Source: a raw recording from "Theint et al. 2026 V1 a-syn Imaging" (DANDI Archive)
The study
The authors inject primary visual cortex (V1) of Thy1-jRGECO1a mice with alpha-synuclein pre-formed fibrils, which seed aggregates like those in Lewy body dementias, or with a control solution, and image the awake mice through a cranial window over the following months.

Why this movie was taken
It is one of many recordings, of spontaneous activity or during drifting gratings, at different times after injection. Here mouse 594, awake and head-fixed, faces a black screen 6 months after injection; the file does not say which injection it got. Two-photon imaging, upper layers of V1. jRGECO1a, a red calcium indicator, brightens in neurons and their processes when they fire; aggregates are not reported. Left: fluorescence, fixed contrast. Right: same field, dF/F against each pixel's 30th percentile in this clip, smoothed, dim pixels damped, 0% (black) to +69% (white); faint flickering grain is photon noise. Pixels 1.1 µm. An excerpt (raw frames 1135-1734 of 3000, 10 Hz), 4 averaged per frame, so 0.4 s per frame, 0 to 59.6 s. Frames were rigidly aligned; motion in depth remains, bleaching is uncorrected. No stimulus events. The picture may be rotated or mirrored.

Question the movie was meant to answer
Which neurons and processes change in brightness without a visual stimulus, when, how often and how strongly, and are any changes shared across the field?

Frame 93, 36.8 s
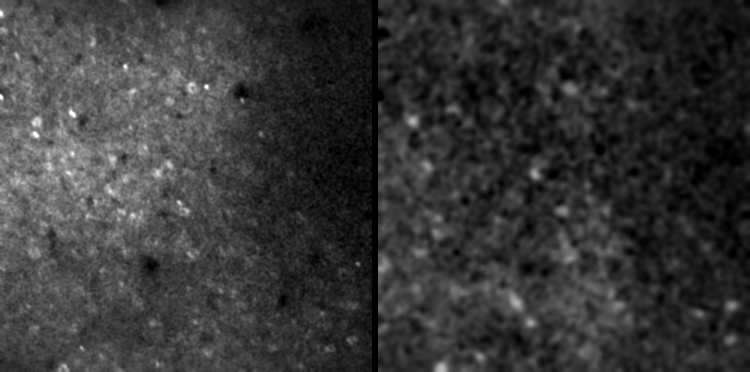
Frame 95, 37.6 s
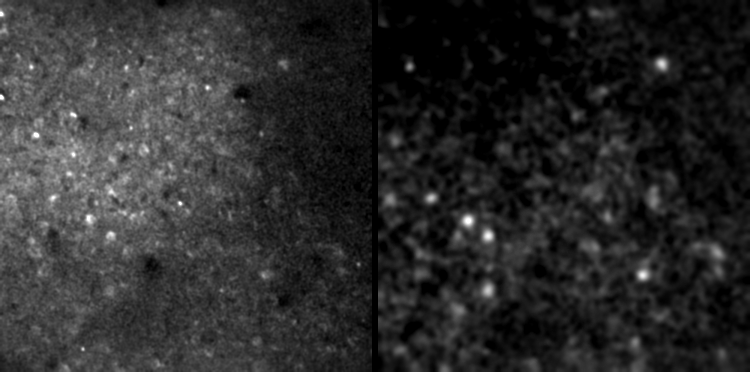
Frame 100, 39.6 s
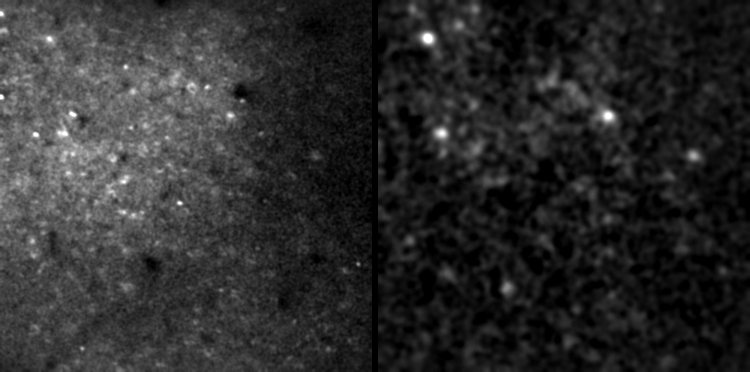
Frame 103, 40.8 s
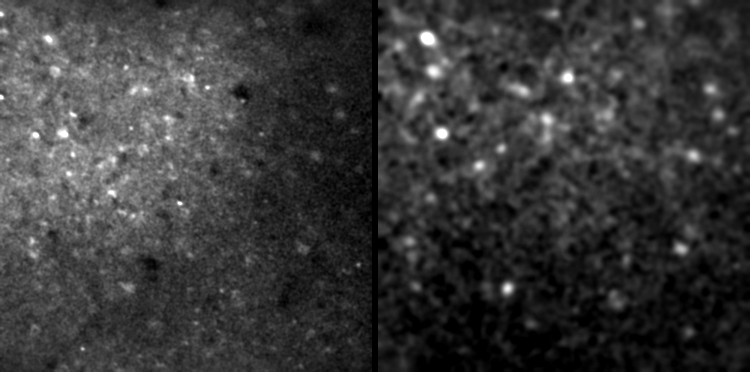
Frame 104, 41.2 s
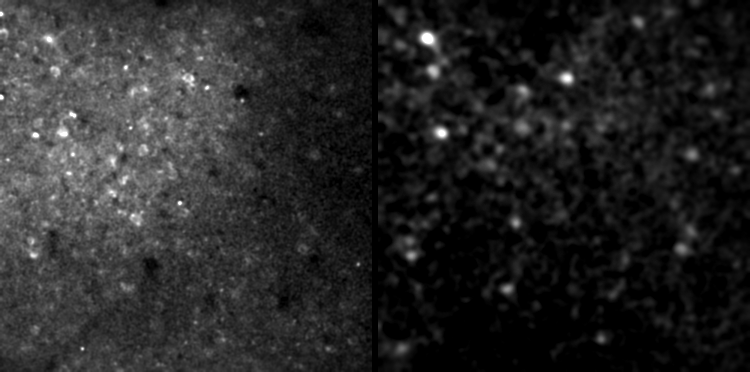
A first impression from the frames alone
A bout of slow, field-wide swings between raised activity and near-silence. The neuropil lifts broadly at 36.8-37.2 s and then alternates with deep troughs, measured in the notes at 42.0, 44.4, 47.2 and 52.0 s. Main peaks are 2-3.6 s apart, and earlier and later swings are smaller. Puncta stay sharp in the troughs, so loss of focus is unlikely. The bout begins with a small tissue shift. Inference: a change of arousal or behavioural state may have put the network into a slow, waxing and waning rhythm with near-silent phases. That is slower than classical delta and surprising if the mouse was alert. The notes say similar swings occur in other recordings of the dataset, so the bout structure is the open point.

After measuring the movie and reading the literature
Mouse visual cortex swings between busy and quiet
In one of six short recordings, a patch of mouse visual cortex with nothing on the screen swung several times in about 16 seconds between raised activity and near-silence; the cause, and whether it is a true rhythm, could not be tested.

For some seconds a patch of visual cortex in a mouse facing a black screen stopped its low-level flicker and swung as a whole between busy and almost silent. This was seen in one clip of one mouse; none of five other clips shows a convincing bout. Whether a change of arousal caused it cannot be tested, because pupil, running and field potential are absent.

The first reader's times hold. Neuropil peaks at 37.2, 40.8, 45.6 and 48.4 s reach 8-15% above baseline; troughs at 42.0, 44.4, 47.2 and 52.0 s fall 8-11% below it. Surrogates with the same spectrum rarely become so uneven.

The swings are mainly neural. All 144 tiles take part. Cell-like spots chosen from frames before the bout follow neuropil measured away from them (held-out rho 0.73; 0-2 active in trough frames, 1-14 in peak frames). Only 88 of 150 spots are dimmer in troughs, so a minority of active cells carries the effect. A laser or blood-absorption change should scale inert puncta; the 15 steadiest, chosen outside the test window, do not change (slope -0.09 +/- 0.15), though all 110 puncta average 0.28 and fine texture 0.40-0.55, so a small optical part is not excluded. Image structure in troughs is intact, unlike in a real displacement at 5.2-5.6 s. Averaging, alignment and display scaling cannot create the swings, but the excerpt may have selected a lively minute.

Two parts of the first account need trimming. A rhythm is not shown: intervals are 2.0-3.6 s and the spectral peak near 0.34 Hz is no sharper than filtered noise gives (p = 0.36). And the opening differs: the lower half brightens at 37 s, the upper at 41 s, with poorer image structure, so movement may contribute. The clean part (42-52 s) coincides with a fall in jitter from 0.25 to 0.07 px.

By inference, the mouse became still and the network ran a few large coordinated fluctuations, as in quiet or drowsy states. Against this, the swings fade while stillness continues, and stillness does not predict larger swings in other movies. Neuropil-cell coupling itself is general, in six of six clips.

The source paper could not be opened. The nearest paper read shows V1 neuropil fluctuating coherently over 200 µm without stimulus locking (PMC5519560); two-photon neuropil also follows field potentials under anaesthesia (PMC9950142). What remains new is one vivid example. A link to synuclein is untestable here. The full 300 s recordings with pupil or running would settle the state question.

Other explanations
1. Ordinary irregular fluctuation that happened to run large, without a state change. For: no significant spectral peak (p = 0.36), similar dips at 2, 6 and 32 s, bout in only 1 of 6 clips. Against: beats stationary surrogates, but this excerpt and window are one choice among many. About 30%; overlaps with the best explanation.

2. Movement-related activation (36.8-41 s) then rebound suppression. For: structure correlation is lower then (0.91-0.94) and the two halves peak apart. Against: repeated synchronous troughs at 44-52 s with jitter 0.07 px. About 20%; overlaps too.

3. Depth motion. Against: structure is as good in troughs as in peaks, and xy shift explains R2 0.08. Counter-evidence: adding whole-image focus correlation raises R2 to 0.69, though active cells themselves lower that measure. Below 5% at 42-52 s; about 15% contribution at 36.8-41 s.

4. Laser gain or haemodynamic absorption. Against: steady puncta do not scale and spots go quiet in troughs. Counter-evidence: over all 110 puncta, many of them probably active, the slope is 0.28 +/- 0.11 (75 of 110 nearer 0); low-variance texture scales by 0.40-0.55. A small contribution is not excluded; below 5% as main cause.

5. Fibril-driven hypersynchrony: injection unknown, one clip, not testable. Below 10%.

6. Brief sleep: head-fixed mice do sleep with eyes open (PMC7758068), but stillness this short is thin evidence. About 10%.

7. Processing. The traces use the left panel with one fixed contrast, so the right panel's dF/F scaling cannot create them. Averaging four frames (0.4 s) blurs but cannot build 2-4 s swings, though oscillations faster than 1.25 Hz could be attenuated or aliased. Rigid alignment does not change brightness. The 60 s excerpt sets the baseline and may have selected a lively stretch, which affects how unusual the bout is, not whether it occurred.

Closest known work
Nearest opened: PMC5519560 (passages read). Neuropil in mouse V1 L2/3, with quiet wakefulness defined by image stillness; stimulus-independent neuropil modulations coherent over at least 200 µm; cites Kerr 2005 for spontaneous neuropil calcium tracking ECoG. Same: field-wide coherent neuropil, stillness read from image motion. Differs: trial noise correlations, OGB/GCaMP6s. Left as new: only the description of one bout of spontaneous swings to near-silence with jRGECO1a.

PMC9950142 (passages read): two-photon neuropil/field signal follows LFP and Up/Down states (about 0.9 Hz). Differs: anaesthetised and faster; says the method does not suit desynchronised states including quiet wakefulness.

PMC5648115 (passages read): wide-field Thy1-GCaMP6 in awake and anaesthetised mice, including the 0.08-0.4 Hz band that contains these swings; a 1.5 Hz peak appears under anaesthesia, not awake. Differs: wide-field, no bout analysis in the passages read.

PMC8643497 (passages read): alpha-synuclein fibril mice, awake S1; synchrony raised during whisking, not in stationary epochs. Differs: area, striatal seeding, per-cell correlations.

PMC7758068 (passages read): head-fixed mice often sleep with eyes open. PMC8632658 (passages read): nothing decisive. PMC6476345, PMC5105162 and PMC10238096: not opened; abstracts in checks describe synchronised states in quiet waking and rapid arousal-linked changes.

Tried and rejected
- Rhythm: AR(1) test p = 0.36.
- Stillness as a general cause: relation changes sign between movies; in the main clip jitter is the same in low and high frames (0.15).
- The earlier active-spot p of 1e-6 treated frames as independent; replaced by a circular-shift test with spots chosen before the bout.
- Universal silencing: not supported; 88 of 150 spots fall.
- Global gain: rejected on steady puncta, only partly on all puncta or texture.
- Vessel holes as a calcium-free reference: they move with the tissue (0.81 against 0.93), so they do not discriminate.
- Positive control: the measure finds a 4.4% component at the 4 s stimulus period in 594's grating clip (background maximum 2.2%) but not in 408's.
- Not available: full 300 s recording, injection group, pupil, running.

